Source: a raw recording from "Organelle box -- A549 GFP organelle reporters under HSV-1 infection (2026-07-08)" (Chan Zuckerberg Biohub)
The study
Live A549 human lung adenocarcinoma cells, each well carrying one GFP-tagged organelle marker (SEC61B, TOMM20, TOMM70, PEX3 or ATP1B3), are left uninfected or given mCherry-tagged herpes simplex virus 1 (HSV-1) at MOI 3 and imaged on a spinning-disk confocal.

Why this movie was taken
It is one of 32 infected fields (wells B2, C2) with this marker, beside 18 uninfected control fields (A2, D2); it was not chosen for what it shows. This is well B2. Top left: GFP-tagged TOMM20, mitochondrial outer membrane, a maximum projection that may not span the cells' whole depth. Top right: label-free phase, one plane. Bottom left: the virus's mCherry, which fills infected cells, one plane. Bottom right: Hoechst (DNA), one plane. Only 7 frames, at 0, 3, 6, 9, 12, 15 and 18 h after virus was added; cells can move, divide or detach unseen between them. 0.351 µm per pixel. Fluorescence is reduced in size and shown at fixed contrast with gamma 0.7; the brightest parts can saturate. Bleaching, drift and focus are not corrected. Fields of one well may overlap and are not independent replicates.

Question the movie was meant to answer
Do mitochondria, cell shape, nuclei and viral mCherry signal change over 18 h after HSV-1 is added, and if so when and in which cells, compared with uninfected controls?

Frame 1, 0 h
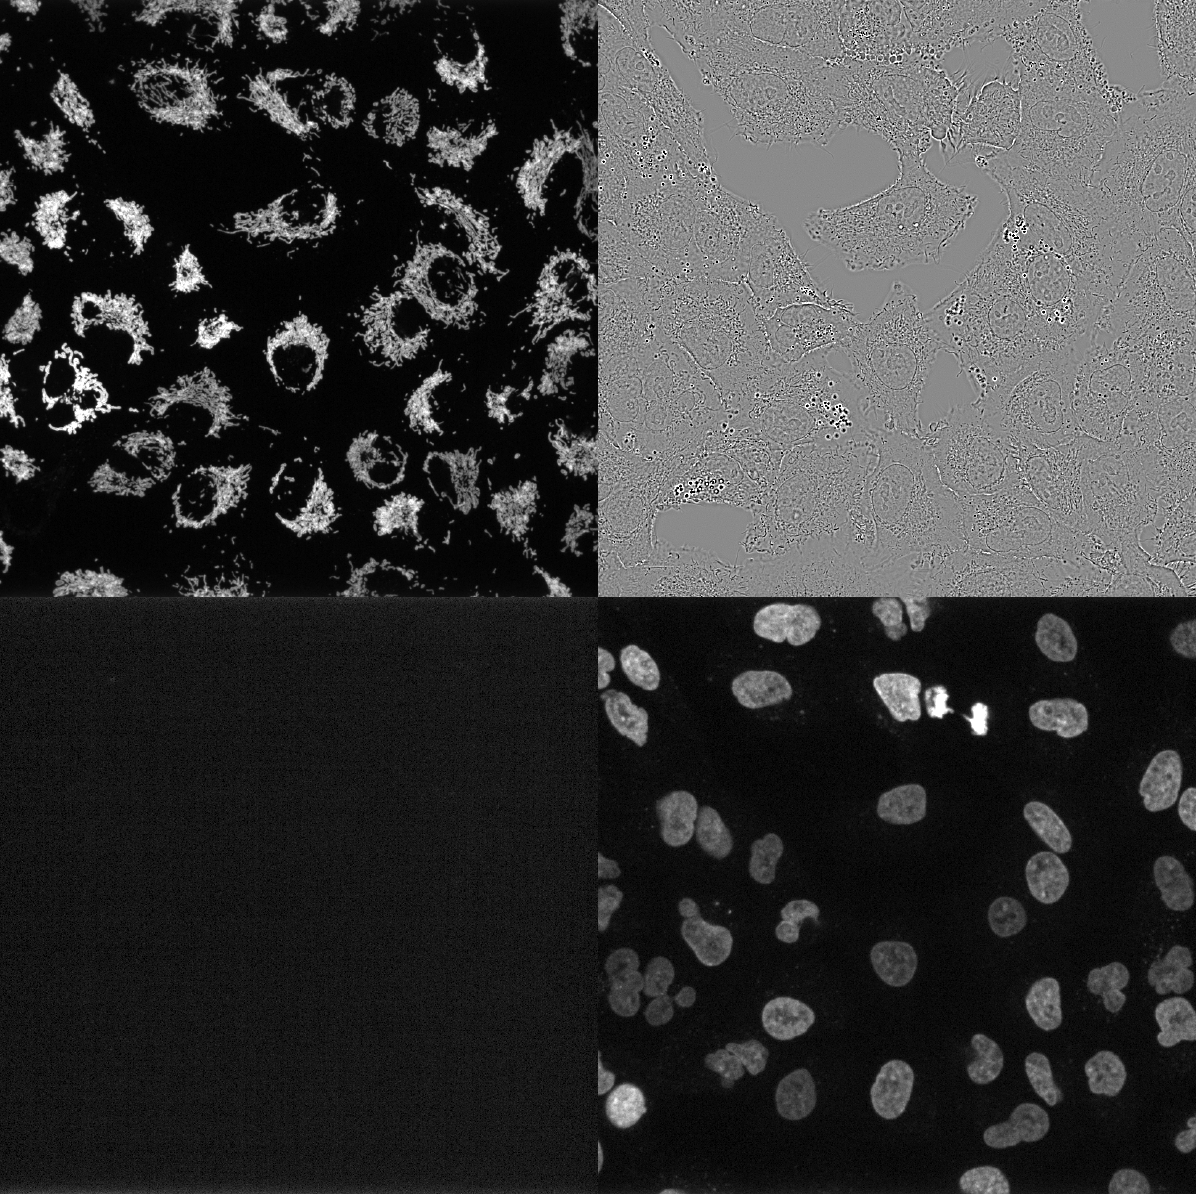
These A549 cells form a spread, nearly confluent epithelial sheet and have not yet begun detectable viral gene expression. The mCherry plane holds only background, as expected when virus has just been added: in HSV-1 infection generally, capsids must travel along microtubules to nuclear pores and release DNA before the nucleus can transcribe viral genes, and the reporter must then be made and mature.

TOMM20 is a receptor of the outer-membrane complex that imports nuclear-encoded proteins, so it maps mitochondrial shape and position rather than respiration or membrane potential. Most cells keep dense thread-like networks around or to one side of the nucleus, with a few separate mitochondria reaching the periphery. One cell with a cluster of nuclear lobes carries unusually bright, thick mitochondria, perhaps from higher tag expression or prior stress.

Most nuclei are smooth ovals with textured chromatin, but several are lobed or fragmented, so such shapes predate any viral effect. Two compact, bright chromatin masses joined by a thin strand probably belong to a late division with a chromatin bridge, although dying cells are possible. The cells lie flat, with ruffled edges beside gaps and refractile granules in some.

The experiment now asks whether infection reorganizes these mitochondria, nuclei and cell contacts.

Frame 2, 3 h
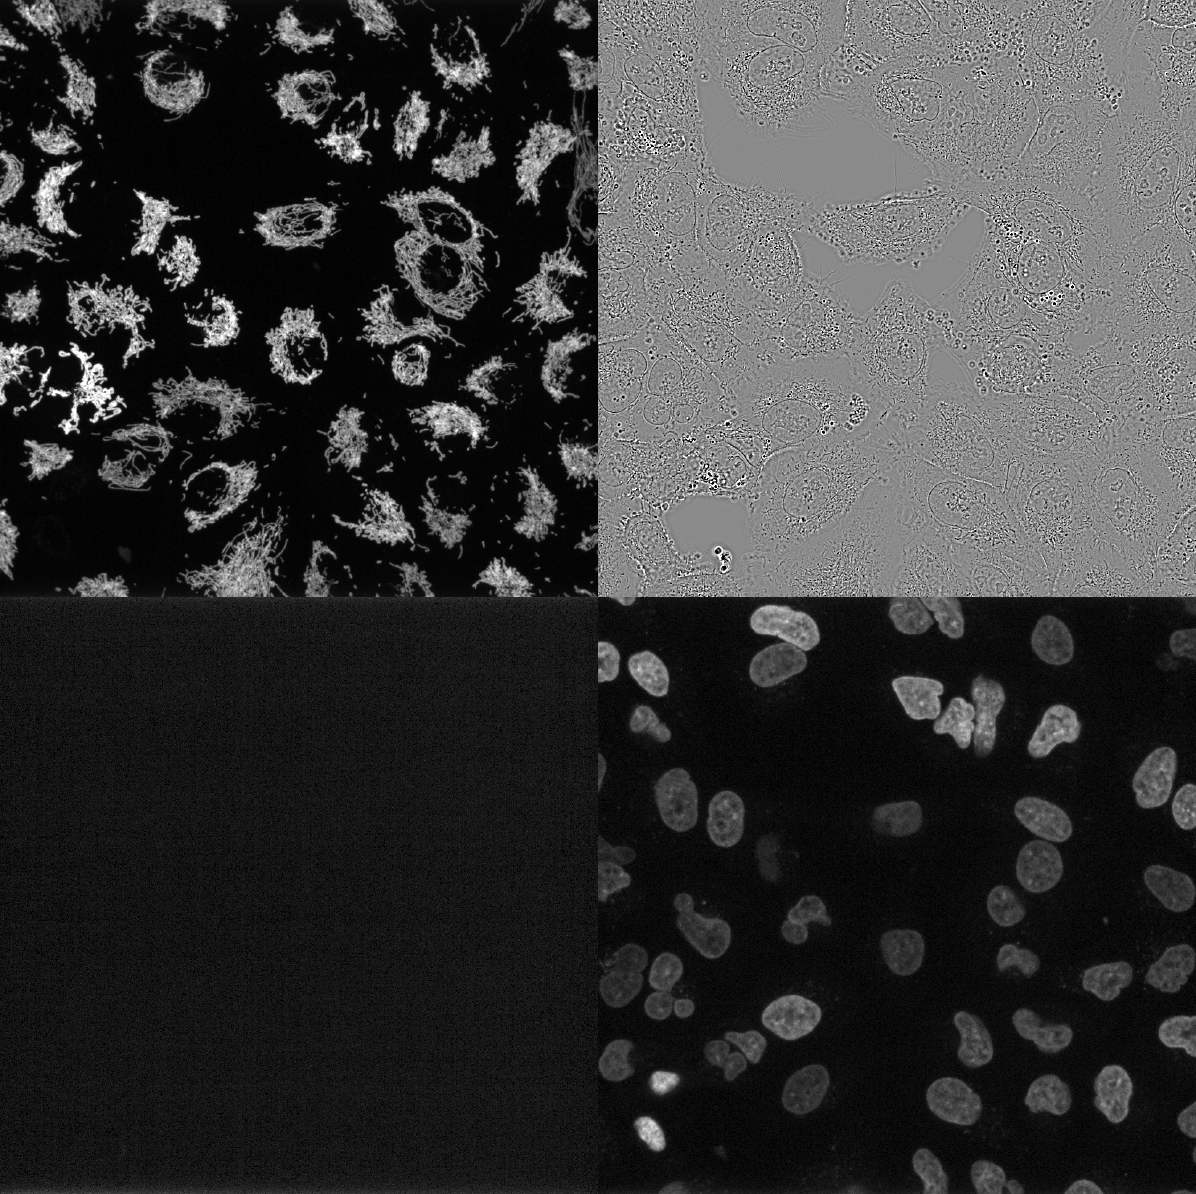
The cells still make no detectable viral mCherry, so any change over these 3 h precedes visible reporter expression. This does not exclude infection, because entry and immediate-early transcription can precede enough mature reporter.

Many mitochondrial networks have opened into longer, better-resolved TOMM20 threads; for the same thread length the field now holds about a fifth fewer separate pieces. In the isolated cell within the gap, the one-sided mass is now a compact cage around the nucleus. Sharper focus could contribute, but three uninfected fields show no consistent lengthening over the same interval while two other infected fields do. The threads may therefore be an early response to the virus or its inoculum, through a fusion–fission shift, motility or altered cell shape.

Division continues: near the two compact chromatin masses now lie two larger, textured nuclei, supporting the late-mitosis reading over death. At the lower-left gap, two small bright nuclei have replaced one large bright nucleus in a weakly tagged cell, probably daughters of an unseen division. Neighbours shift and reshape the gaps, and small refractile vesicles line more cell borders, but the sheet stays flat, without widespread rounding.

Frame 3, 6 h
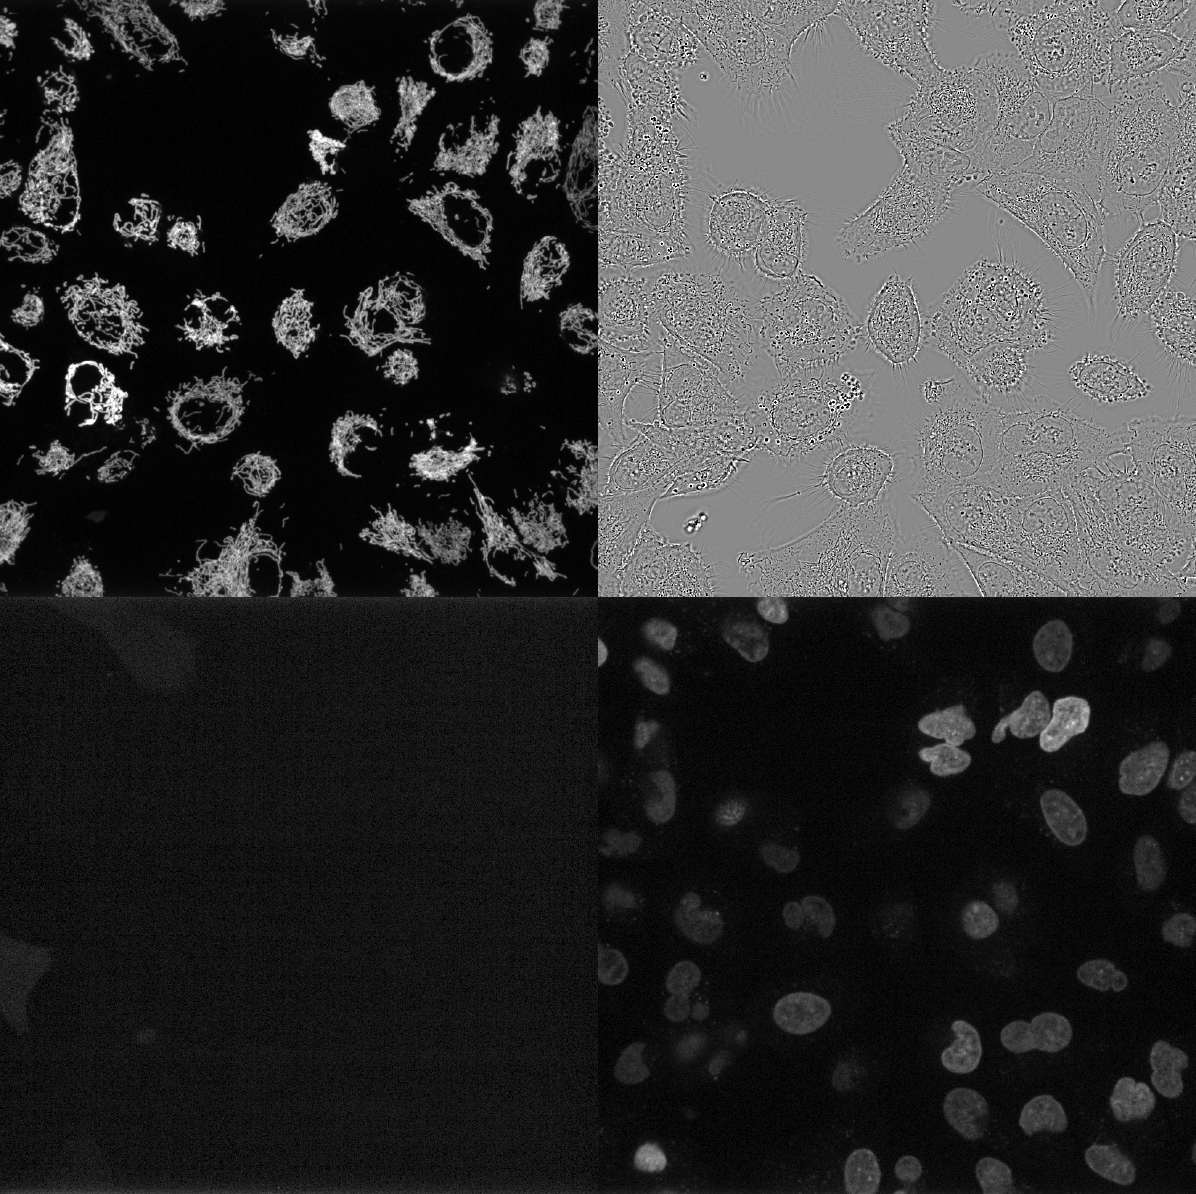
The epithelial sheet is coming apart, and the first cells have begun making detectable viral mCherry. Reporter faintly fills at least four cells: a spread cell at the upper gap, one at the left edge, a small compact cell near the lower-left gap and, weakest, a cell at the bottom edge. Viral gene expression has started there.

Many cells have pulled inward: cell-free gaps grow from about 14% to 27% of the field, several cells are oval or rounded, and fine radiating fibres, probably retraction fibres still anchored to the substrate, fringe their margins. Uninfected sheets do the opposite over these hours, spreading to close their gaps, so contraction goes with the infected wells. Loss of adhesion with actomyosin contraction, a known HSV-1 cytopathic effect, could explain it. Yet the most contracted cells lack detectable mCherry, while the upper positive cell remains spread, so rounding probably precedes enough reporter or follows exposure to the inoculum.

Mitochondria follow cell shape: long TOMM20 threads gather into rounder perinuclear cages, mostly without fragmenting. One shrunken cell shows only sparse puncta, from fragmentation or mitochondria lying outside the projection. Several nuclei look dim and blurred, probably lifted from the Hoechst plane by rounding rather than losing DNA.

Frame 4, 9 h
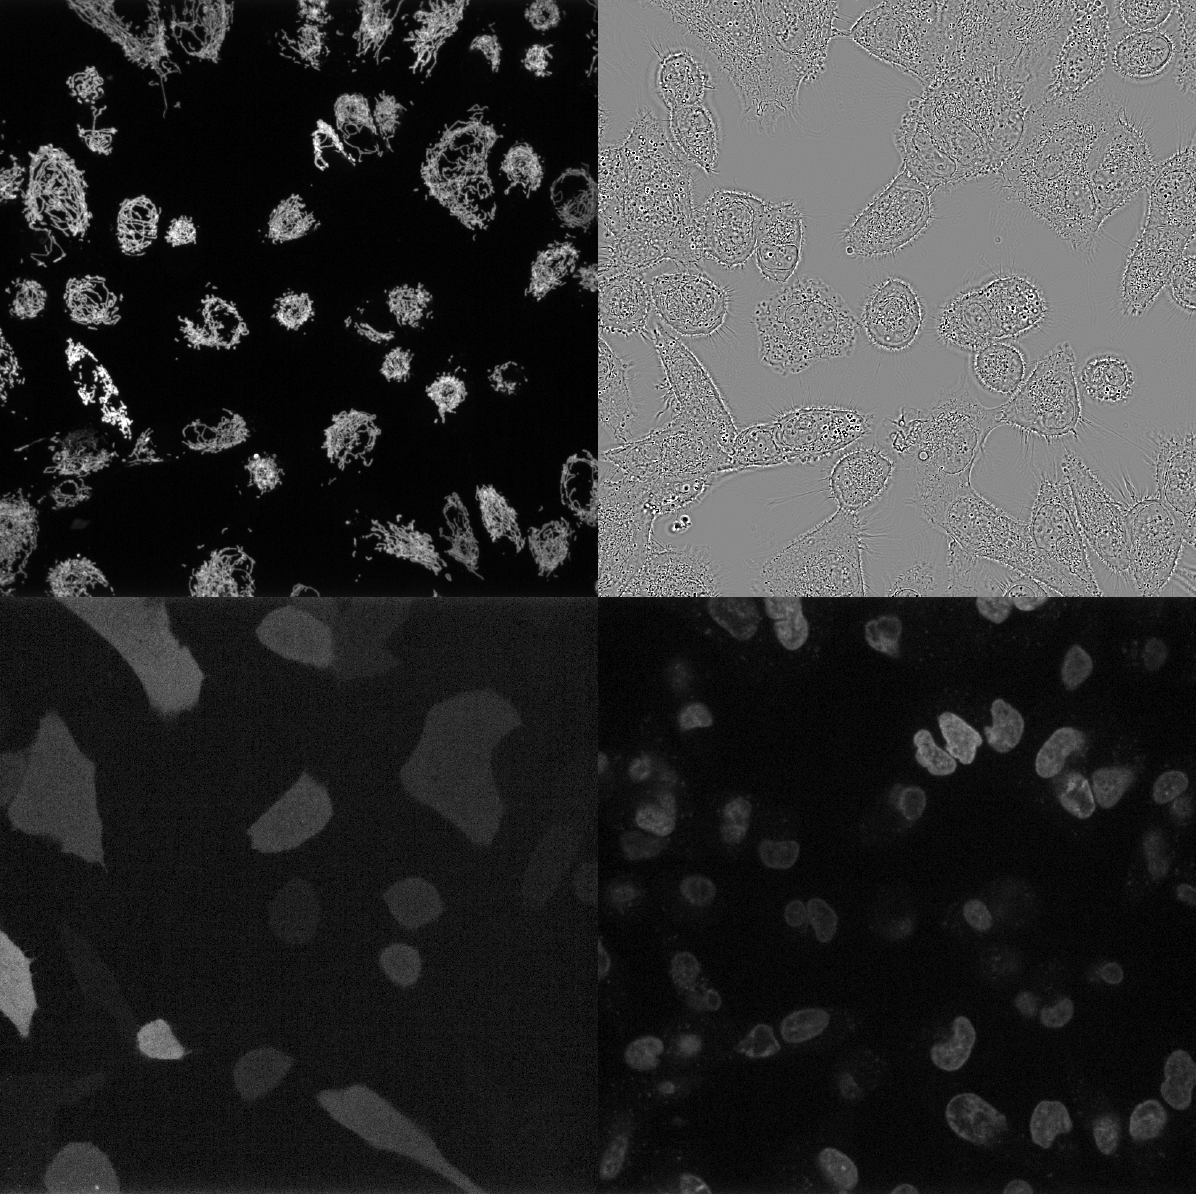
Viral gene expression has now spread through the field: roughly a dozen cells make clear mCherry, several more are faint, and those faint at 6 h are much brighter. The staggered onset probably reflects different genome doses, entry times and cell states; even under a common infection protocol, HSV-1 expression onset differs by more than 3 h between cells (PMC5671993).

The sheet keeps retracting, with gaps now about 36% of the field against 27% at 6 h. Several cells that had contracted by 6 h without reporter now express it, so in them contraction preceded detectable mCherry. Yet the rounded pair beside the left gap remains negative, while the upper positive cell stays spread, so reporter level does not predict rounding.

TOMM20 networks survive early expression and are now at their most thread-like: a large, spread positive cell keeps long threads, whereas small round cells pack shorter-looking mitochondria around the nucleus. Elongated mitochondria are described at 8–12 h in other HSV-1-infected cells (PMC11045090). The unusually bright network has broken into thick clumps as its cell elongated, with at most faint mCherry. The cell with sparse puncta now shows a partial mitochondrial ring, favouring incomplete projection at 6 h.

Some nuclei, including one in an elongated positive cell, show brighter DNA rims, possibly chromatin displaced by viral replication compartments; focus could contribute.

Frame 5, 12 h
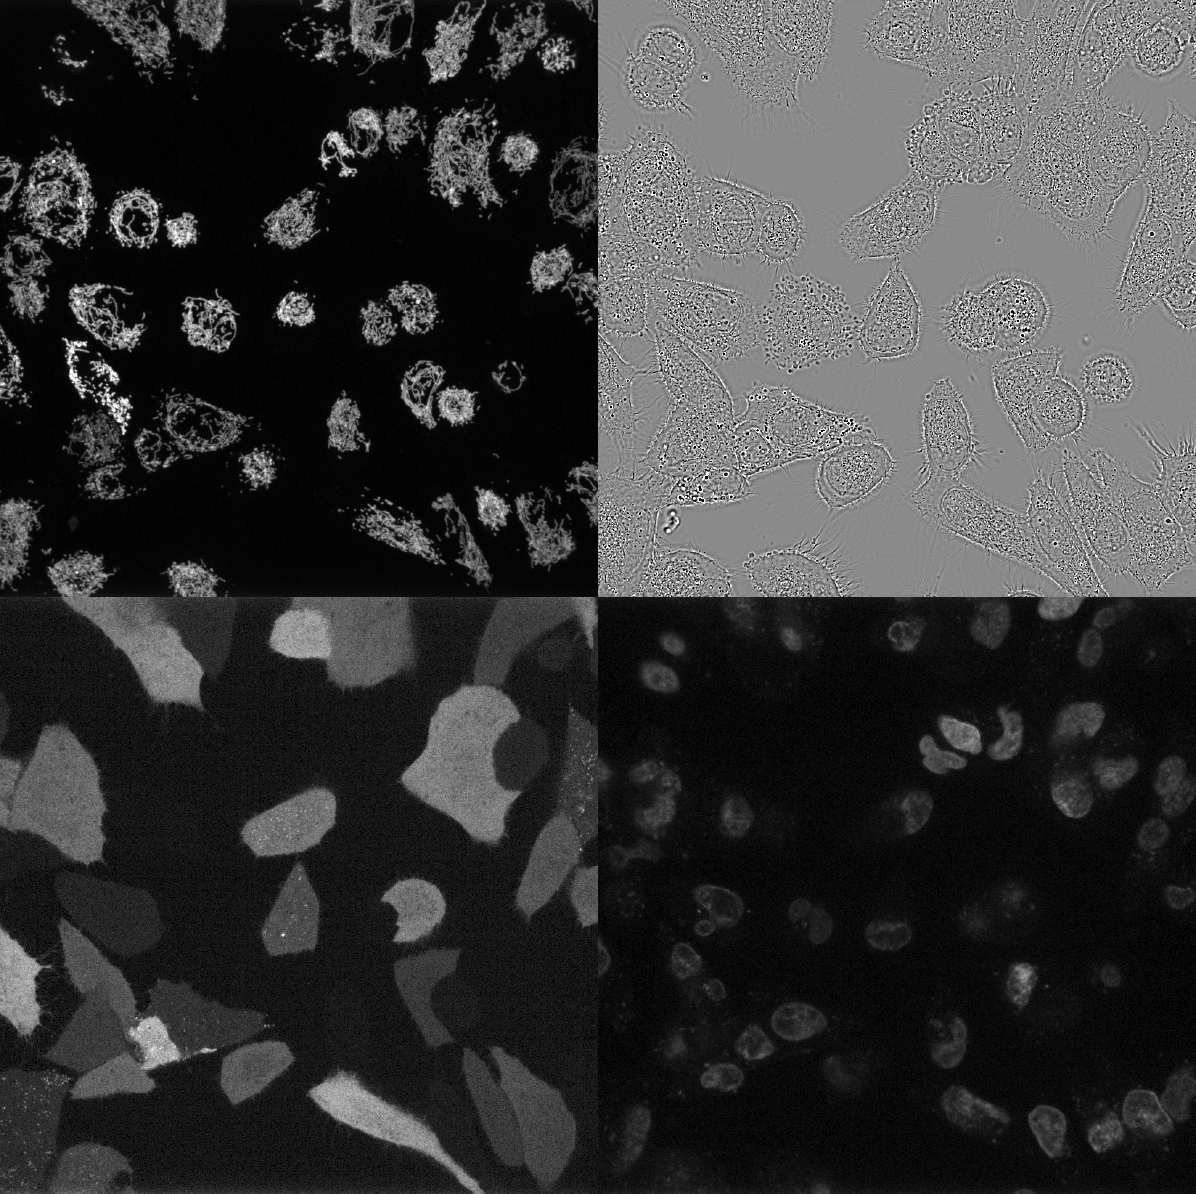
Viral gene expression has now reached most cells: the early expressers are brighter, and roughly a dozen more have crossed detection. The pair beside the left gap is at or barely above background, and the heavily granular spread cell next to it is negative, so neither rounding nor granularity marks reporter-positive infection here.

Contraction stops advancing and is reversible in single cells. The round central cell has become a broader teardrop as its mCherry rose, and an oval cell to its left has spread with faint reporter. The sheet as a whole does not recover: gaps still occupy about 35% of the field, whereas uninfected sheets have nearly or largely closed theirs.

Several positive cells gain bright mCherry puncta, perhaps reporter accumulating in lysosomes or at viral assembly sites; these images cannot tell which.

Mitochondria now begin to shorten. Long TOMM20 threads survive in some cells, but networks break into more separate pieces, and areas with strong mCherry hold about 60% more pieces per thread length than reporter-negative ones. Fission accompanying infection could explain this; cell thickness may contribute. The unusually bright network, now in a clearly positive cell, clumped before strong expression. More positive cells have DNA-rimmed nuclei with dim interiors, a pattern absent from control nuclei, supporting chromatin displacement by probable replication compartments.

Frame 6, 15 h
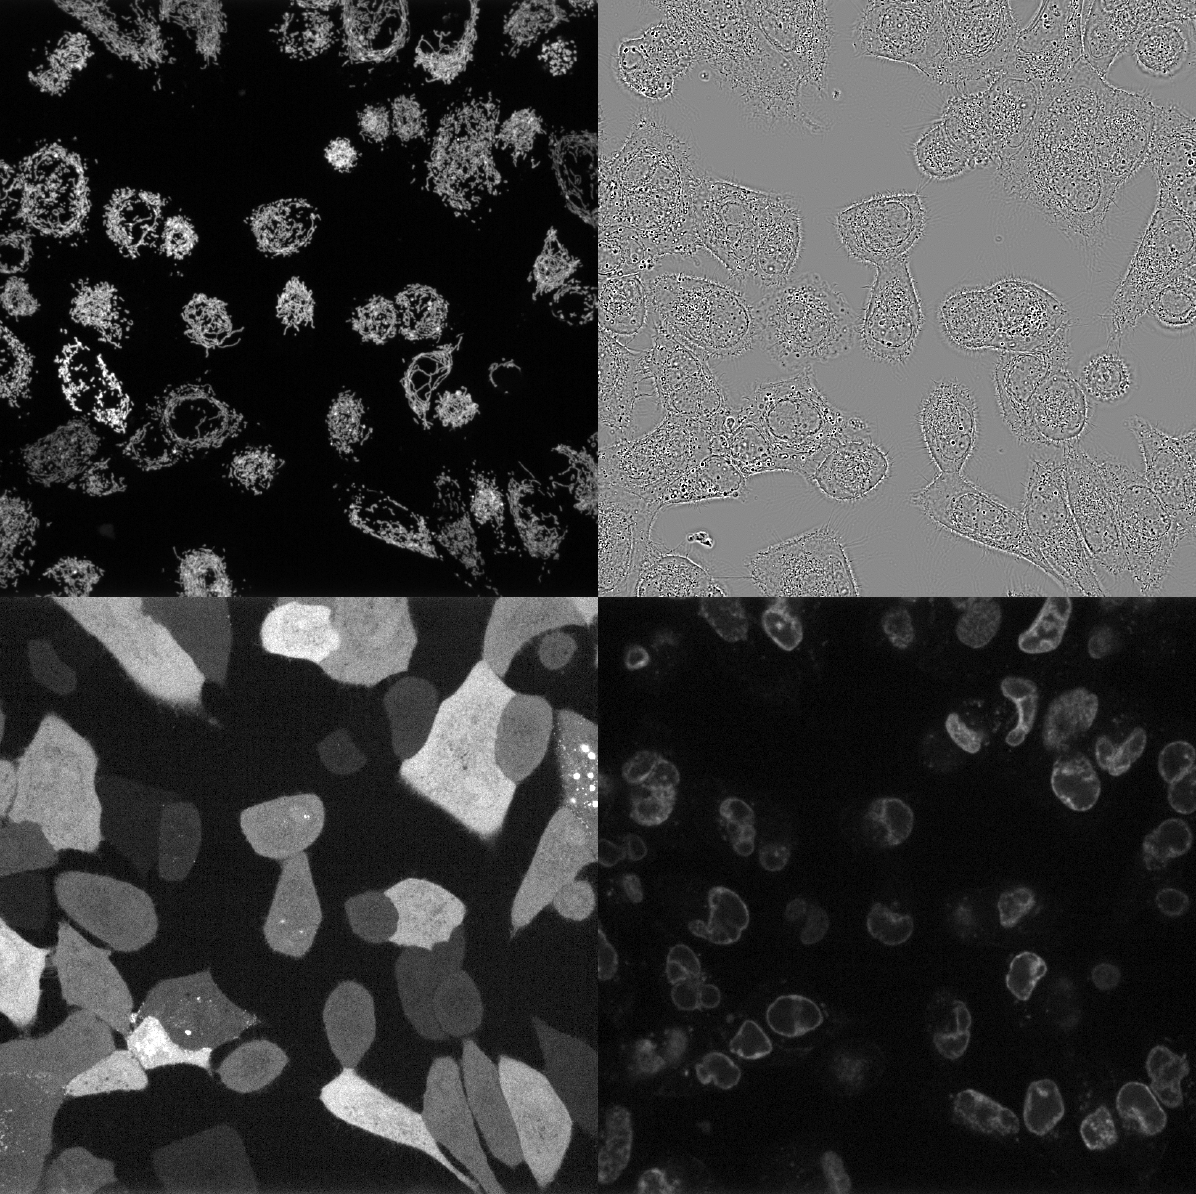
Viral gene expression now reaches nearly every cell. Early expressers keep brightening, and the late pair beside the left gap has finally become clearly, though weakly, positive. An oval cell in the lower centre rose from barely detectable to moderate mCherry within 3 h, so accumulation can be fast once it starts. The granular spread cell and an isolated round cell remain negative, perhaps delayed, restricted or uninfected.

In many positive cells, chromatin forms sharper rims and strands around dim nuclear interiors. Uninfected nuclei keep evenly textured chromatin throughout, so this goes with infection. HSV-1 replication compartments are known to enlarge and merge while host chromatin moves to the nuclear edge (PMC6832731), which probably explains it, although better focus may sharpen the rims. The granular negative cell's nucleus lacks such a clear rim.

The late pair broadened as reporter appeared, but the sheet as a whole stays open, with gaps still about a third of the field.

Mitochondrial shortening spreads: many positive cells now hold short, granular TOMM20 pieces around the nucleus, while the granular negative cell keeps longer threads. Some positive cells still retain threads, and the unusually bright mitochondria have become a beaded ring. Larger mCherry puncta in the right-edge cell suggest growing reporter accumulations of unknown identity.

